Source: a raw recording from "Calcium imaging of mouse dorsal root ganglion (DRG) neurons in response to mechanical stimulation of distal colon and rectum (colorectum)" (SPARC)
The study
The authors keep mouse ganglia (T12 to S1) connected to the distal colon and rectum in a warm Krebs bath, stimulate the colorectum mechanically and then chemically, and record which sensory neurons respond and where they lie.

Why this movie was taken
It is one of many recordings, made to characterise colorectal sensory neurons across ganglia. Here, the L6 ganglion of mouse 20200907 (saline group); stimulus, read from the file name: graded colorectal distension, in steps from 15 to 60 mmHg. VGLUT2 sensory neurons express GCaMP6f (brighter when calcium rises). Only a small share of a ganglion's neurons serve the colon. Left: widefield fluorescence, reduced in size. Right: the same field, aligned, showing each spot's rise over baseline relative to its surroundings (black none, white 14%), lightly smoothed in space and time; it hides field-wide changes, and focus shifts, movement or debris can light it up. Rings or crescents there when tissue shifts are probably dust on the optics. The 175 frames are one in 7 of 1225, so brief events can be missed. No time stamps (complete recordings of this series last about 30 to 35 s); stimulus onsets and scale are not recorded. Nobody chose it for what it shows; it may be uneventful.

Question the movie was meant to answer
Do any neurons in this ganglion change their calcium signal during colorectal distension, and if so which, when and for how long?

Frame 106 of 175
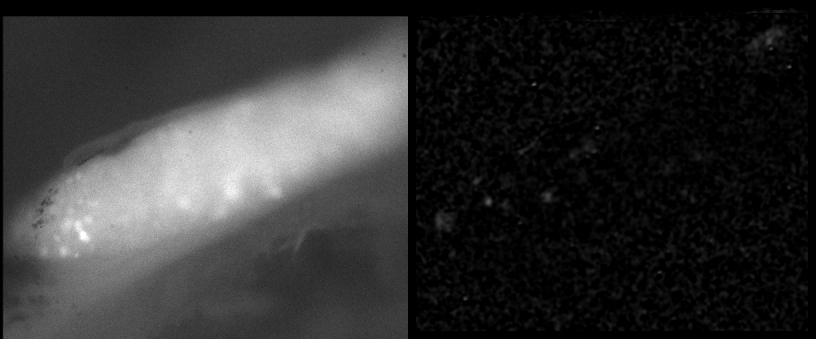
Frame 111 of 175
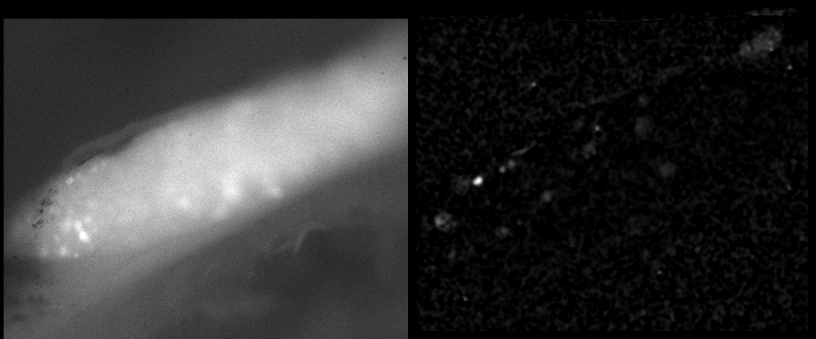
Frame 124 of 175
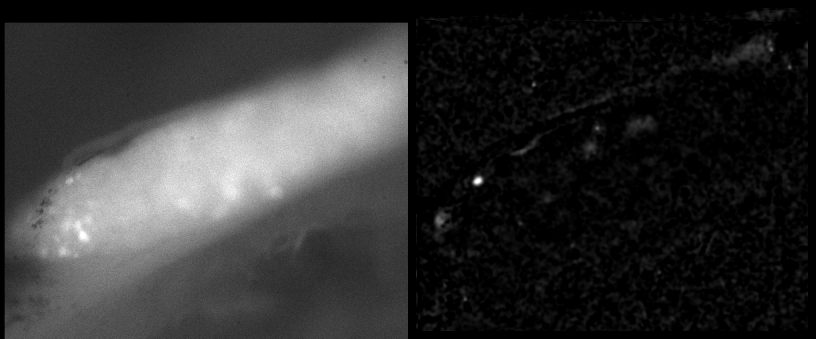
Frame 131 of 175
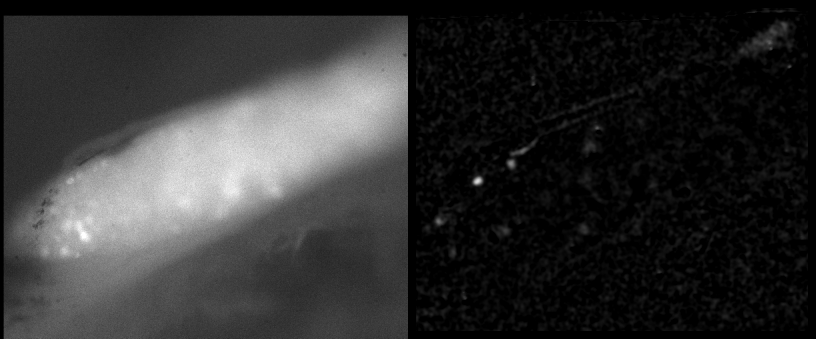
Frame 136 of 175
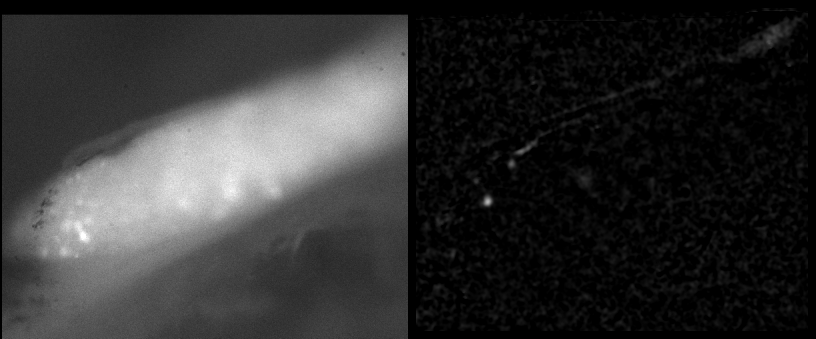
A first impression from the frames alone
A distension-active neuron goes nearly silent during the largest step and fires after release. Seen: the partner rises in the second and third displacements, gives only a brief small rise at the start of the fourth, stays near baseline, then climbs at about frames 131-136 to become the strongest rise in the ganglion. It holds, then decays with an uneven tail by about frame 157. The tissue is almost still from about frame 132, so both rise and fall happen at one position, and the leading cell falls to baseline without recovering when the partner fades. Known: slowly adapting stretch afferents normally fire during stretch and stop on release. Inference: depolarisation block or spike failure at strong stretch, an after-discharge, a response to gut contraction on release, or an ending that is compressed at high pressure. The earlier notes report the same pattern in a second recording of this ganglion.

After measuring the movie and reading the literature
Gut-stretch neuron quiet at hardest stretch, active after
In one mouse, one sensory nerve cell that lit up during two middle stretches of the bowel stayed almost dark during the strongest stretch and lit up again within about half a second of its end, in both of the two recordings that include the cell; why is not known.

Sensory neurons serving the gut wall are expected to fire more as the wall is stretched harder and to stop when stretch ends. One cell in this L6 ganglion does otherwise. The tests that would show why (a calcium-insensitive marker, repeated and randomised steps, gut pressure, axon spikes, full-rate frames) cannot be run here.

Stimulus times are not recorded, but the border of the stabilised frames shows how far the ganglion was pulled: four pulls, the last largest, released at frame 130. They match the published 5 s steps of 15 to 60 mmHg in number and order; the pressures are inferred.

In the raw panel the partner cell ignores step 1, rises 10% in step 2 and 18% in step 3, and sits near 3% in step 4, slightly above its final baseline. It rises from frame 131, peaks near 11% at 136-140 and fades by about 157. The lead cell responds in all four steps and then decays. A field-wide search for sites brighter after release than during step 4 ranked the partner first.

The second recording contains the same cell, placed by the field offset. It responds in steps 2 and 3, is at baseline in step 4 and rises after release by only about 3%; it also rises late in step 1, unlike in main. Pull profiles and lead responses suggest separate trials. So the count is one cell, one mouse, two of two recordings. Lyr3 does not include it, and none of three movies from other mice shows such a site, a weak negative because few active sites were detected in two of them.

Focus is the chief worry. Sharpness, some static cells and, in Lyr2, the lead's spot width did change with step 4, and other sites also dimmed. But most of these changes persisted after release, when the partner reappeared, and a speck over the partner stayed sharp. A depth change confined to this cell is not excluded.

The cause of the silence is untested. Spike failure and mechanical unloading of the ending both fit; the onset burst expected of block is weak. Contraction on release is possible because the 2021 bath lists no muscle relaxant, but it does not explain the silence, and no rise followed the four releases of steps 2 and 3. The largest step always came last, so load and order are confounded.

The source paper's classes include no cell that drops out at the top pressure. The nearest report opened is a rare, unstudied group of bladder afferents inhibited by noxious stimuli, which fire constitutively. What is left as new is drop-out plus rise on release in one colorectal neuron.

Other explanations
1. Focus, tilt or movement hides a cell that is active throughout (about 12%). For: step 4 has the largest displacement; after release the tissue rests where step 3 was seen. Optics did change. In Lyr2 the lead's spot width goes 4.23, 3.68, 3.77 px (step 3, step 4, after release) and two static bright spots gain contrast (39.4, 46.3, 44.3; 29.4, 33.4, 34.9). In main local sharpness is 4.04, 3.60, 3.47 and one static cell drops 22.7, 20.3, 20.2. Whole-field sharpness in main falls as the partner rises. Weak step 4 fits at the partner landed off-centre (2.8 px, 5.6 px) with narrow widths, probably noise. Against: nearly all these measures changed between step 3 and step 4 and stayed changed after release, when the cell reappeared, so they do not track it; the whole-field measure fell at release but stayed low when the cell faded. In main the lead's width is 2.60, 2.60, 2.56 and another bright cell is 56.0, 56.0, 57.7; the Lyr2 speck over the partner stays sharp (-30, -33, -33). Displacement is within 2 px of final by 131-135 but fluorescence climbs to 136-140.
2. Gut contraction or after-discharge on release (about 15%). For: the 2021 bath lists no nifedipine, unlike 2019; muscular afferents respond to contraction. Against: does not explain the silence; lead cell shows no such rise; 0 of 4 releases of steps 2 and 3 show it.
3. Fatigue or cumulative load (about 5%): largest step always last. Against: recovery within about 0.5 s. Load and order are not separable.
4. Other, including neighbouring neuropil (about 3%): surround is nearly flat; bleaching cannot fall and rise.

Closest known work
Nearest: PMC13254814 (opened, passages read), mouse bladder afferents with noxious steps to 60 cmH2O. Same: a rare fourth class 'inhibited by noxious stimuli' was 'occasionally observed' and not studied. Differs: bladder, constitutive firing, and no excitation at middle loads or on release in the passages read. Left as new: drop-out at the top step plus rise on release in a colorectal neuron that is active at middle loads, in one cell.
PMC7991386 and PMC6513768 (opened): same preparation and stimulus; threshold classes only in the text read.
PMC6288476 (opened, passages): review; muscular afferents respond to stretch and contraction; no silence at top load in those passages.
PMC3791392 (opened, passages): stretch-activated endings in mouse colon under nifedipine; no off response in those passages.
PMC4983075 (not opened; abstract opening seen): bladder afferent firing shows hysteresis with pressure.
From memory, unchecked: older pelvic nerve work described phasic on-off units; two searches did not reach it.

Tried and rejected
Focus loss tested by spot width, static cell contrast, speck contrast and sharpness: optics change between step 3 and step 4, but mostly do not reverse when the cell reappears; judged unlikely, not excluded. Same trial filmed twice by the two-camera rig: unlikely, since step 4 displacement differs (16 v 22 px at frame 106), lead responses in step 1 differ (19.6 v 3.5) and fast fluctuations correlate only 0.19 and 0.07. Second off-type site above 2% in Lyr2 (x 204, y 142) fluctuates all through: not counted. Lyr3 site (x 79, y 243) has a late peak but stays below 2% over step 4: not counted. First pass on other-mouse movies treated stacked panels as side by side: discarded, redone in a check.
PROCESSING. The result is in the raw left panel, so the baseline-relative right panel, its smoothing and display scaling did not produce it. Keeping 1 frame in 7 can hide brief bursts in step 4 but cannot create a rise lasting seconds. Reduced size and prior stabilisation leave residual shifts of about 1 px, corrected locally; widefield blur from other depths remains.

